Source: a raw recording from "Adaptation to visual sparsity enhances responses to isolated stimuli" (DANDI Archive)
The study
The authors image genetically targeted neurons of the motion-vision pathways in living, head-fixed Drosophila viewing light and dark patterns, and ask how these neurons adapt to stimulus sparsity, that is, whether contrast changes are rare and isolated or dense.

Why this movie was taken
It is one of many recordings across cell types, not chosen for what it shows, and may be uneventful. It shows Mi1 neurons, medulla cells of the ON (brightening) pathway, in the optic lobe of a female aged 2-7 days (listed genotype +;UASGC6f;R19F01). GCaMP6f is brighter when calcium is higher. One two-photon plane. Top: fluorescence. Bottom: difference from each pixel's clip median (grey none, white brighter, black dimmer). First minute (0-59.69 s, 195 frames) of a 15 min recording; each frame averages 4 raw frames, about 0.31 s, at the stated 13 frames/s (the file also carries a conflicting rate of 3). Which stimuli were given, and when, is not recorded; nor is scale. Background was subtracted and images smoothed; bleaching and remaining motion were not corrected. Speckle is photon noise; paired black and white edges may be tissue motion; faint stripes may be stray stimulus light. The picture may be rotated or mirrored.

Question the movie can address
Does Mi1 fluorescence change during this minute, and if so where, when, and together or separately across the field?

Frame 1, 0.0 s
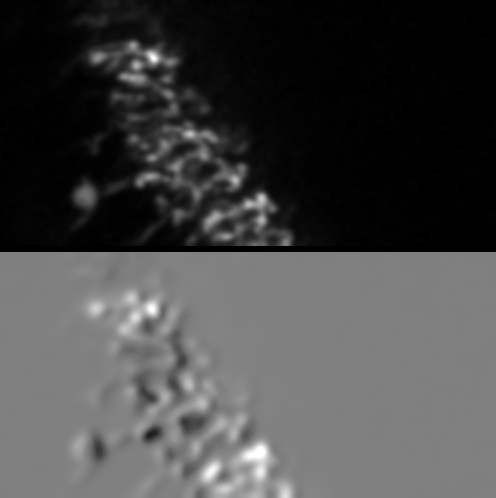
Mi1 neurons are columnar ON-pathway cells, one per medulla column, so the array maps visual space. Other work shows that light makes photoreceptors release histamine, which hyperpolarises L1; less L1 glutamate then reaches glutamate-gated chloride channels downstream, so Mi1 depolarises. This inhibition is not the only route, since Mi1 ON responses also need GABA receptors and survive loss of the GluClα channel from Mi1 alone [PMC6845231]. Calcium then enters its arbors, and Mi1, which is cholinergic, helps excite T4 motion detectors [PMC5435463]. GCaMP6f reports that calcium, with a decay of several hundred milliseconds. The study asks whether such cells adjust their responses when contrast changes are sparse or dense.

Here the labelled neurites form a band of beaded, partly ring-like arbors from neighbouring columns, probably cut obliquely through one medulla layer. One rounded cell body sits outside the neuropil, in what is probably the medulla cortex. A thin fibre runs from the arbors toward it, but a dark gap separates them, and the soma's own visible process points away from the fibre, so the two may belong to different cells. The arbors outshine the soma, as expected where membrane and synapses are concentrated, though resting brightness also depends on GCaMP amount and focus.

Arbors at both ends of the band exceed their clip median, while the middle is mixed. Raised calcium is possible there, but the soma's bright and dark opposing edges show the tissue is displaced from its median position, so this single frame cannot establish activity.

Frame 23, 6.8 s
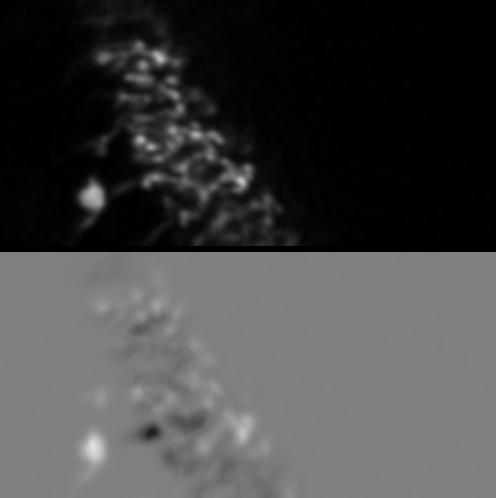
Groups of Mi1 arbors change calcium at different times, which suggests that their columns receive separate visual input. The group at the end of the band farthest from the soma dims within about 1 s, stays low to about 3.4 s, is up again by 5.5 s, then partly falls. Arbors at the opposite end stay bright for about 2 s and then fade, while their neighbours toward the middle peak near 2 s. The middle arbors stay low until 5.5 s and are brighter at 6.8 s. Bleaching cannot explain the recoveries, and a uniform focus change would not readily give opposite signs. Local contrast changes, releasing or restoring inhibition driven by L1, are a probable cause, but the stimulus is unknown.

One brief rise is shared: at 4.0-4.3 s most of the array brightens, the cut-off end most, and it is low again by 4.9 s. A second Mi1 fly in this dataset brightens across its array at 4.3 s too, so a common stimulus is likely.

The soma nearly doubles between 4.0 and 4.6 s and then holds while the arbors fall. Calcium probably rose there, although the tissue also settles in position over these seconds and a focus shift could contribute. The tissue moves sideways again by 6.8 s, making fine differences in that frame less reliable.

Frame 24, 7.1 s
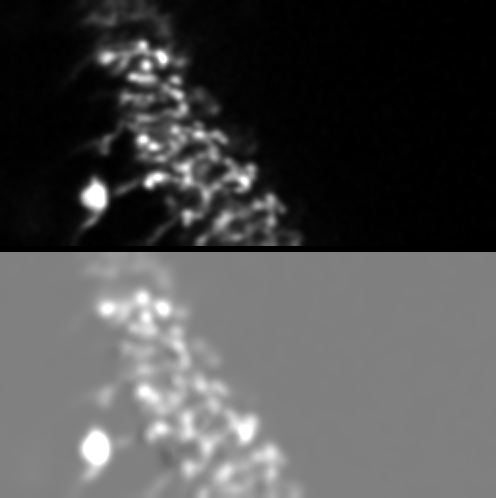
Nearly every labelled part of the Mi1 population brightens together within one frame of about 0.3 s, unlike the earlier staggered changes. Arbors along the whole band rise to very roughly twice their 6.8 s level, including the dim group farthest from the cell body and the arbors at the fibre's entry that were well below median. The soma more than doubles, and its process and the thin fibres in the cortex brighten too, while the unlabelled background stays dark.

A field-wide brightening could do this by hyperpolarising L1 in all columns at once, releasing every Mi1 from inhibition, and GCaMP6f can rise this fast. A second Mi1 fly in this dataset brightens throughout its array at 7.4 s, almost the same moment, which makes a shared visual stimulus the likeliest cause and a chance movement of this fly less likely. The tissue does shift sideways just before and during the rise, and arbors, fibres and soma rise by broadly similar proportions, so a focus or detection change could still add to it. A fall that differs between arbors, fibres and soma would favour calcium.

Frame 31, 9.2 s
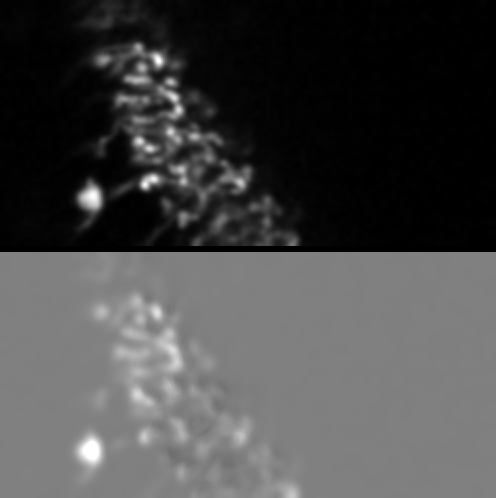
The Mi1 arbors lose their shared high signal at different times, returning to column-by-column behaviour. The array stays bright to 7.7 s, and the end cut off by the field edge rises further at 7.4 s. Arbors near the fibre's entry then drop first, some falling below median at 8.0 s while both ends remain high. The ends fade by 8.6 s, and the cut-off end is mostly near median by 8.9 s. Meanwhile, arbors between the middle and the opposite end brighten again at 8.9-9.2 s.

This staggering cannot come from a simple jump in excitation or detection and favours local calcium differences. Probably L1-driven inhibition returned at different times as contrast changed across columns, with calcium clearance and GCaMP6f unbinding smoothing each fall.

The soma loses about half of its rise by 9.2 s, far more slowly than the cortical fibre that points toward it, which is back below median by 8.0 s. Two neighbouring structures in the same cortex fading at such different rates argue against refocusing and for slow somatic calcium clearance, in a cell that may not own that fibre. The tissue keeps drifting sideways, so fine contrast is less reliable.

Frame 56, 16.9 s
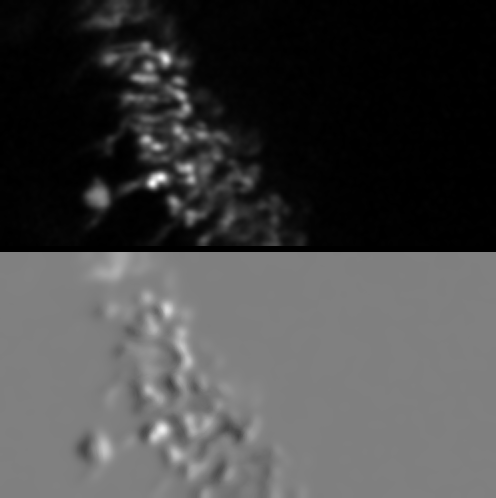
Calcium activity passes between groups of Mi1 arbors, and a second abrupt rise of the whole population then interrupts it. Arbors between the middle and the uncut end of the band climb to a strong high by 10.5 s and are still high at 11.7 s. By 12.9 s they have partly faded and arbors around the fibre's entry are below median, while the cut-off end has brightened. These opposite changes argue against a shared gain change or bleaching, and probably reflect L1-driven inhibition being lifted and restored in different columns.

At 13.2 s, 6.2 s after the 7.1 s rise, every part of the array brightens within one frame. The soma, which had faded over several seconds while the arbors rose, brightens by about three quarters in the same frame, and its process and the thin cortical fibres brighten too. The arbors are mostly near median by 14.5 s, while the soma fades with a time constant of about 1.2 s. A second Mi1 fly brightens at 12.9-13.2 s as well, so a repeated field-wide stimulus is the likeliest cause, though a sideways step comes with it here.

By 16.9 s the arbor at the fibre's entry is bright again, suggesting a local calcium rise, but the tissue has shifted sideways, so much of the other fine contrast is displacement.

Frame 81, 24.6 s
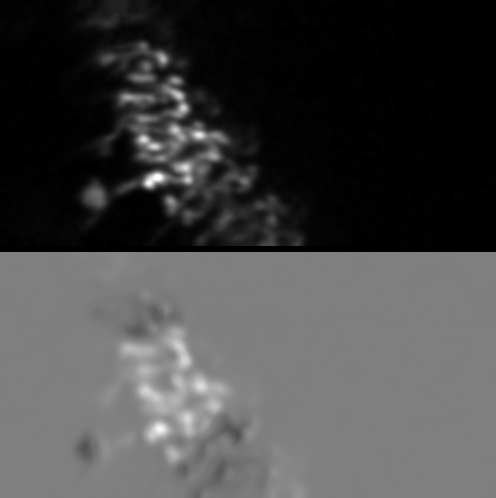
Calcium in the Mi1 array jumps to a brief shared high, drops to a broad low, then rises again in only part of the array. Arbors between the middle and the uncut end are already bright by 18.2 s. At 19.4 s every part of the array brightens within one frame, including the cut-off end, 6.2 s after the previous shared rise. The soma barely changes, and the tissue steps in the opposite direction from the 13.2 s event, so this shared rise is hard to attribute to focus or gain. A field-wide brightening recurring about every 6 s fits better.

By 20.9 s most arbors have dimmed, with the middle and the fibre's entry falling well below median. The soma again barely changes, and the arbor pattern persists, so neither a drop in excitation nor focus explains the fall. Probably a dark phase across many columns restored L1-driven inhibition.

Recovery is local. Arbors toward the uncut end partly rebound at 22.2 s and dip at 23.4 s, as a few middle arbors rise. By 24.6 s the middle is strongly bright while the uncut end is below median and much of the cut-off side stays low, consistent with separate column inputs.

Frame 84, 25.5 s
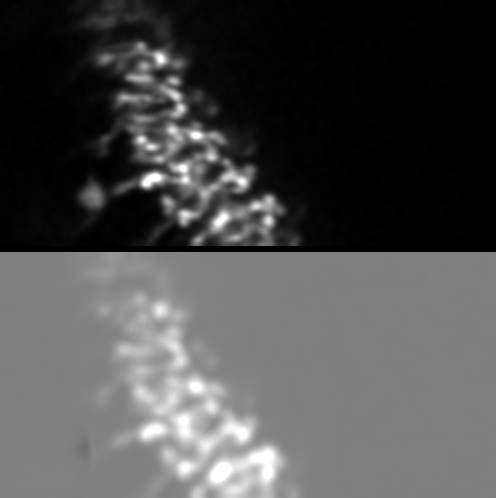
Calcium now rises in the Mi1 columns that were still low on both sides of the active middle, so the array reaches a nearly shared high through staggered recruitment. Arbors toward the cut-off end are mostly near or below median at 24.9 s, then jump by 25.2 s and climb further by 25.5 s to become among the strongest in the array. The uncut end stays low at 24.9 s, reaches about median at 25.2 s and exceeds it modestly at 25.5 s. The middle, already high, changes much less.

Probably brightening reached these flanking columns after the middle, silencing L1 and releasing their Mi1 cells from glutamate-gated inhibition; GCaMP6f can follow calcium entry this quickly. The soma stays nearly steady, which argues against a gain jump and contrasts with the 7.1 s event, when soma and arbors rose together. A slight sideways shift cannot explain such large, regionally timed rises. Without a stimulus record, a moving edge and separate local brightenings cannot be told apart.

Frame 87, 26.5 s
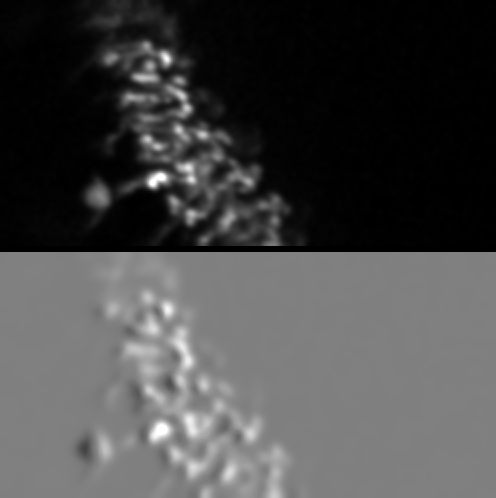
Calcium is now falling across the Mi1 array, with timing that again differs between columns. Arbors at the cut-off end, among the strongest at 25.5 s, lose much of their signal by 25.8 s and more by 26.2 s. The uncut end instead reaches its high at 25.8 s, then declines modestly. The middle fades gradually, yet the arbor where the cortical fibre enters stays strongly bright at 26.5 s.

Darkening could have restored L1's glutamatergic inhibition, earliest at the cut-off end. Equally, the brightening may have persisted while the cells' responses decayed, since in other work Mi1 calcium peaks at light onset and decays to a plateau within 2 s [PMC6845231]. Either way, calcium clearance and GCaMP6f decay would shape a fall this fast.

The soma's brightness holds nearly steady, arguing against a gain drop. The tissue shifts sideways by 25.8 s and stays there, producing the soma's paired edges and making small arbor differences unreliable, but not the broad fade at the cut-off end.

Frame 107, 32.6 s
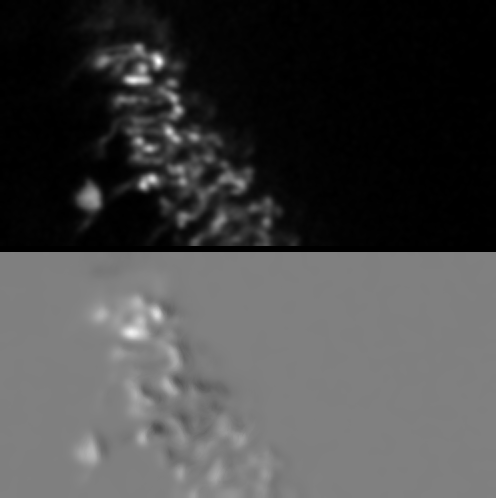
Calcium in the Mi1 array splits into groups of columns, rises everywhere at once, then falls again except at the uncut end. By 27.4 s, arbors between the uncut end and the middle have dropped to or below median, and they stay low through 29.5 s. Arbors around the fibre's entry dip, then rebound by 28.6 s and remain high to 30.5 s, while the cut-off end falls below median. High and low groups side by side probably reflect local L1-driven inhibition being lifted in some columns and restored in others.

At 31.1 s the whole array brightens within one frame and the soma doubles, its own process with it. This comes about 6 s after the previous shared high and 24.0 s after the 7.1 s event, the last time the soma rose this strongly. A second Mi1 fly brightens across its array at 31.7-32.0 s. A repeating field-wide stimulus is therefore the likeliest cause, with the soma answering only some repeats, although tissue movement comes with it.

By 32.6 s the middle has dropped sharply and the cut-off end partly, while the uncut end stays bright and the soma remains raised. A gain drop cannot explain that difference, though further sideways displacement creates some fine dark edges.

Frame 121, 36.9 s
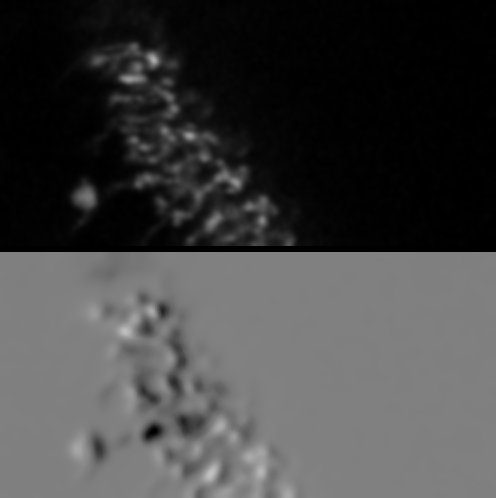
Low calcium spreads from the middle Mi1 columns to the cut-off end, then recovers in stages. The middle and the fibre's entry are well below median by 33.2 s, while arbors between the middle and the cut-off end are still high. Those arbors and the cut-off end fall by 34.8-35.4 s. Arbors at the uncut end fade partly but stay at or above median, and their neighbours toward the middle hold a modest high. Probably L1 inhibition returned to successive column groups, but a moving dark edge and separate local darkenings cannot be told apart.

By 36.3 s most middle arbors have recovered to about or above median, while the fibre's entry and cut-off end remain low. By 36.9 s the cut-off end has brightened as the uncut end dims. Further sideways displacement creates many of that frame's paired edges, but not these opposite regional changes.

The soma declines gradually to near median by 35.4-36.3 s, consistent with slow somatic calcium clearance, though focus drift could contribute.

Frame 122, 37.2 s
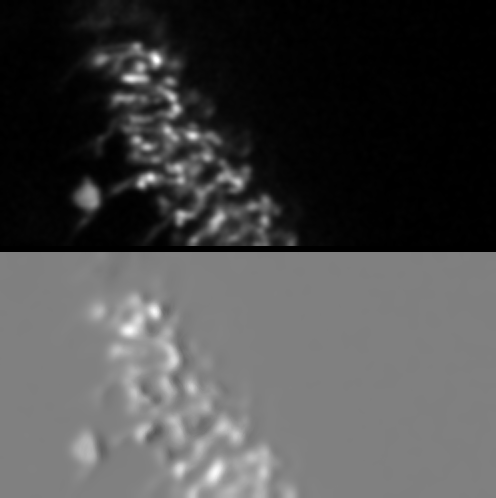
Nearly the whole labelled Mi1 population brightens within one frame, as it has about every 6 s. Arbors at the uncut end, through the middle and at the fibre's entry go from mixed or low to mostly above median. The cut-off end, already high, gains proportionally less. The soma brightens by about two thirds, and its process and the thin cortical fibres brighten too, while the tissue moves partly back from its 36.9 s displacement.

The rise follows the 31.1 s one by 6.2 s and the 13.2 s one by 24.0 s, and like that one it brings a moderate soma response. A second Mi1 fly brightens at 37.2-37.5 s. Such regular timing, shared between animals, favours a repeated field-wide brightening that hyperpolarises L1 and releases these Mi1 cells together.

The simultaneous rise in arbors, fibres and soma still leaves room for a focus contribution from the movement. The movement itself may be locked to the stimulus, since in other work flies use muscles to move their retinas with visual motion [PMC10103069]. The uncut end's dimming at 36.9 s may likewise have been partly displacement.

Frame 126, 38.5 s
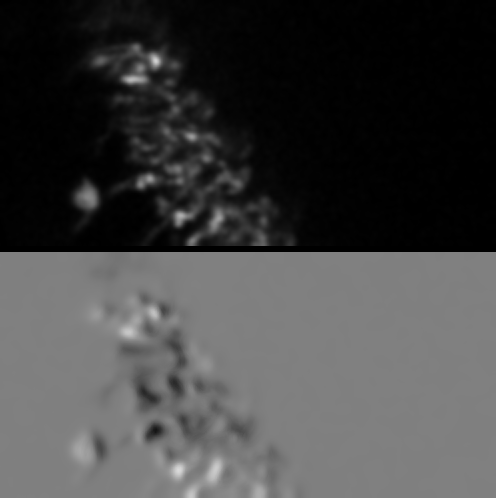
Calcium falls through the middle Mi1 columns after the shared high, while some arbors at both ends keep a raised signal. From 37.2 to 37.5 s most of the array loses brightness, whereas the soma does not. The middle and the arbor at the fibre's entry then sink steadily below median by 38.5 s. At the cut-off end, several arbors on the soma's side still exceed median at 38.5 s, whereas those on the opposite side fade to near or below it. The uncut end also holds a few bright arbors.

The tissue barely moves during this fall, so a continuing focus change is an unlikely cause of these regional differences. Probably L1's glutamatergic inhibition returned mainly to the middle columns, or their responses decayed sooner, with calcium clearance and GCaMP6f unbinding spreading the fall over about a second. The soma falls only after 37.5 s, reaching near median by 38.5 s. Arbors dropping while the soma holds also shows that the 37.2 s rise was more than a brief passage through focus, and that calcium contributed to it.

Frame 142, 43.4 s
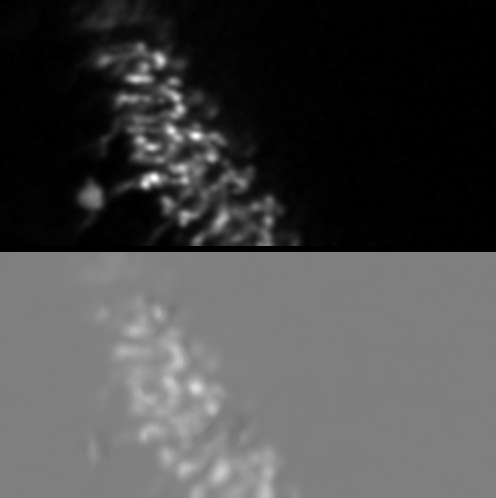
Calcium in the Mi1 array refills column group by column group, starting at the fibre's entry, and then jumps everywhere at once. The entry arbor and its nearest neighbours switch from well below median to above it by 39.4 s, while the middle stays low through 40.0 s. By 40.9 s the middle and the arbors between it and the uncut end are bright. Meanwhile the cut-off end fades, falling mostly below median by 41.8 s, and a small arbor group across the band from the fibre's entry also stays low through 42.5 s. L1-driven inhibition was probably lifted at different times in different columns; the sustained highs could reflect prolonged or repeated brightening.

At 43.4 s every part of the array brightens within one frame, most at the cut-off end, leaving nearly the whole array modestly high. This is 6.2 s after the previous shared rise and 24.0 s after the one at 19.4 s, which also left the soma unchanged. The steady soma argues against a gain or focus jump, so a field-wide stimulus is the better explanation.

Sideways displacement around 40.9-42.5 s makes fine edges unreliable, but not these regional shifts.

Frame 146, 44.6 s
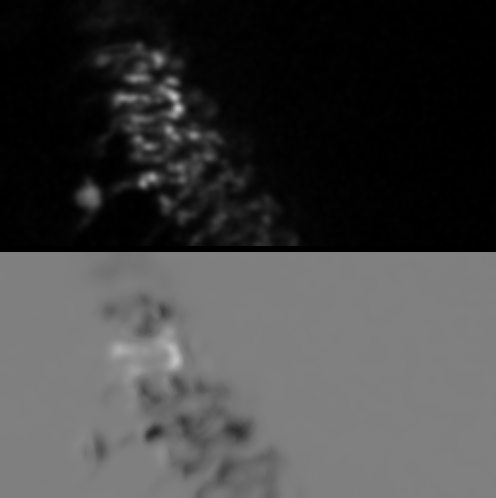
Calcium falls across nearly the whole Mi1 array within about a second, then rises again in just one narrow group of columns. The uncut end drops first, below median by 43.7 s, while the cut-off end is still high. The middle and the fibre's entry are mostly below median by 44.0 s, and the cut-off end follows by 44.3 s. The soma holds nearly steady, so a gain drop is unlikely. Probably darkening restored L1's glutamatergic inhibition in column groups at slightly different times, though decay of a shared response would look similar.

Arbors between the uncut end and the middle only fade toward median, then jump well above it at 44.6 s while their neighbours on both sides stay low. So sharp a boundary suggests local brightening over one or a few columns. Stray stimulus light is unlikely, because the unlabelled tissue alongside stays dark, and sideways displacement cannot brighten one group alone. The rise is seen in only one frame so far.

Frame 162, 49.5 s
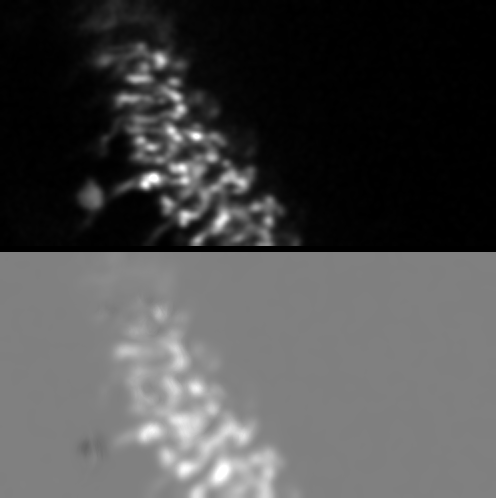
Calcium activity shifts along the Mi1 array toward the cut-off end, then nearly the whole array becomes high. The narrow group seen at 44.6 s is back near median by 45.5 s, when arbors just toward the middle are bright; these mostly fade by 46.2 s. By 48.0 s the middle and the fibre's entry are strongly bright, with low columns on both sides, and this sharply bounded high persists at 48.6 s. By 49.5 s both flanks have joined, the cut-off end most strongly and the uncut end only modestly.

The same broad order, from near the uncut end through the middle to the cut-off end, ran 24 s earlier, between about 22 and 25.5 s. The repeat suggests that a stimulus sequence sets the order, probably by lifting L1-driven inhibition over successive column groups. The dip at 46.2 s still leaves separate local brightenings as likely as one moving edge.

The soma stays below median throughout, so a gain or focus jump is a poor explanation for this shared high. The cortical fibre brightens with its bright entry arbor and dims with it, so it is probably that arbor's own neurite and not the soma's.

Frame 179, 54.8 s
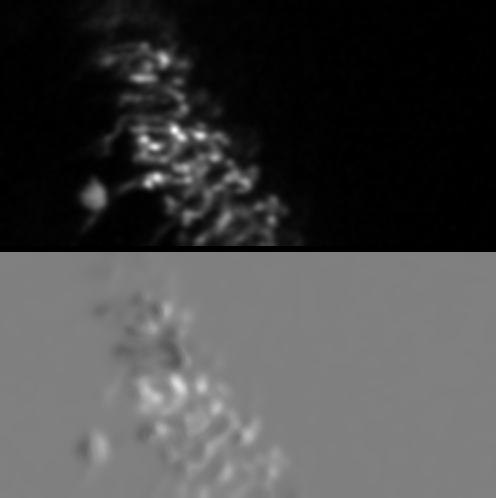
Calcium in the Mi1 array changes from a broad high to opposite states in adjacent column groups. The cut-off end, strongest at 49.5 s, is mostly below median by 51.4 s, then partly recovers. Arbors just beyond the middle, toward the uncut end, fall below median by 52.3 s and are lowest at 53.8 s, while the middle arbors beside them rise sharply by 52.9 s. This border lasts to 54.8 s, although the high side weakens. Within the high group, the fibre's entry fades by 53.8 s as arbors across the band from it peak.

A border this sharp and lasting probably marks a contrast edge, with L1's glutamatergic inhibition restored on one side and lifted on the other. Surround inhibition, known for Mi1 from other work, could deepen the low side. Sideways displacement outlines the soma and some arbors at 54.8 s, but cannot explain the broad dimming at 53.8 s, which has no matching bright edge.

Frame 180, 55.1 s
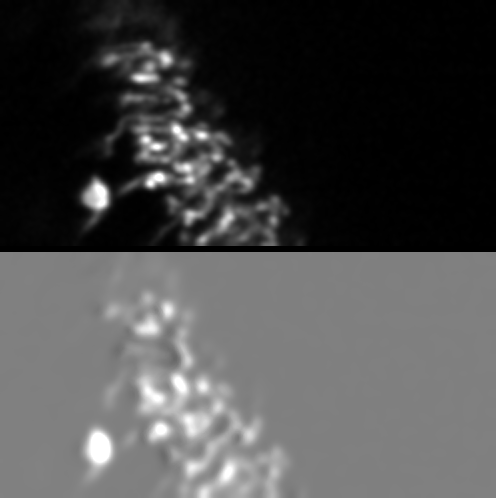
Nearly the whole labelled Mi1 population brightens within one frame, once more about 6 s after the last shared high. The soma changes most, more than doubling from near median to brighter than many arbors. Its process and the thin cortical fibres brighten too, while the arbors gain less.

This is 24.0 s after the 31.1 s rise and 48.0 s after the 7.1 s rise, the two other occasions when the soma responded this strongly, and a second Mi1 fly brightens across its array at 56.3 s. A stimulus that repeats, including a phase to which this soma responds best, explains that timing better than chance movement. A sideways step comes with the rise, so the movement may be evoked by the same stimulus and focus may add something, but between events the soma's brightness does not depend on where the tissue sits. The soma need not follow the arbors seen here, because its own process leads elsewhere and most arbors belong to other cells.

The column pattern partly survives: the low group beside the middle climbs only to around median, while the middle stays high and the fibre's entry and uncut end brighten clearly. The earlier contrast border may therefore persist beneath the shared rise, with field-wide brightening hyperpolarising L1 across the array.

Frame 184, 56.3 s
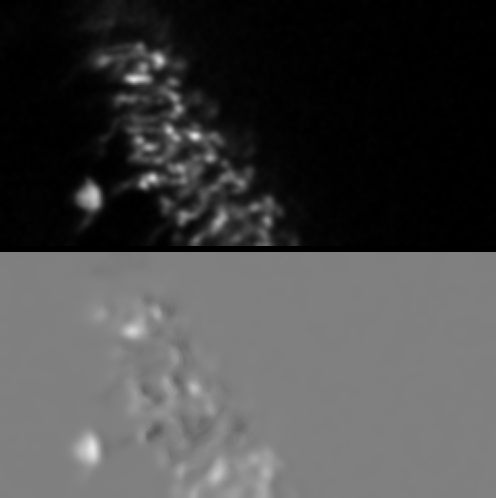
Calcium stays high longest in Mi1 columns at the cut-off end, while the shared high drains from the rest of the array over about 1 s. Cut-off arbors rise further at 55.4 s as the middle and the fibre's entry begin to fade. They remain clearly above median at 56.0 s and partly so at 56.3 s, when the middle is near median. One arbor group at the uncut end also stays high. Probably L1's glutamatergic inhibition returned later to these columns, or brightening reached the cut-off end last.

The gradual, regionally uneven fall shows that calcium drives much of the 55.1 s event. The cortical fibre is below median by 56.0 s while the soma beside it is still about twice its median, fading with a time constant near 1.2 s. Tissue drifting out of focus would not readily separate such close structures, so slow somatic calcium clearance is the better reading. Sideways movement from 56.0 s makes the small dark patches near the fibre's entry unreliable as calcium lows.

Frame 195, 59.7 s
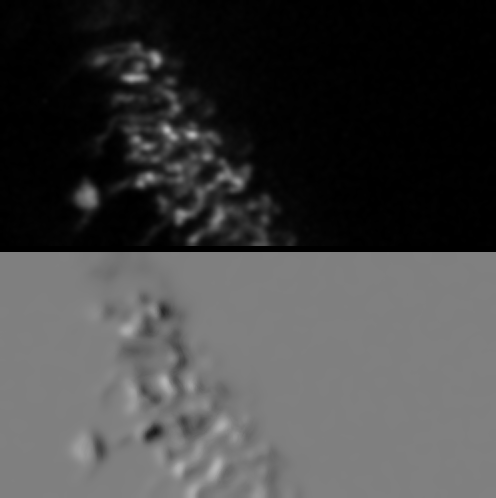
Calcium in the Mi1 array ends the minute in separate column groups. Middle arbors on the cortex side rise modestly above median at 56.9 s as the cut-off end fades toward it, then decline partly by 57.8 s. Meanwhile their neighbours toward the uncut end sink below median and stay low. Arbors across the band from the fibre's entry dip most at 57.5 s, recover by 58.5-59.1 s and are partly above median at 59.7 s, whereas the fibre's entry, already low, darkens further from 58.5 s. Such opposite timing probably reflects local release and return of L1's glutamatergic inhibition.

The soma fades gradually toward median, probably through slow calcium clearance. Growing sideways displacement gives it paired edges by 59.7 s and makes fine contrast, including part of the fibre-entry low, unreliable.

Across this minute, staggered changes between column groups alternated with shared rises of the whole array about every 6 s from 7.1 s onward. That regularity, and matching times in a second Mi1 fly, point to a repeated visual stimulus, although movement at some rises may add to their size. Without stimulus records, adaptation to sparsity cannot be judged.

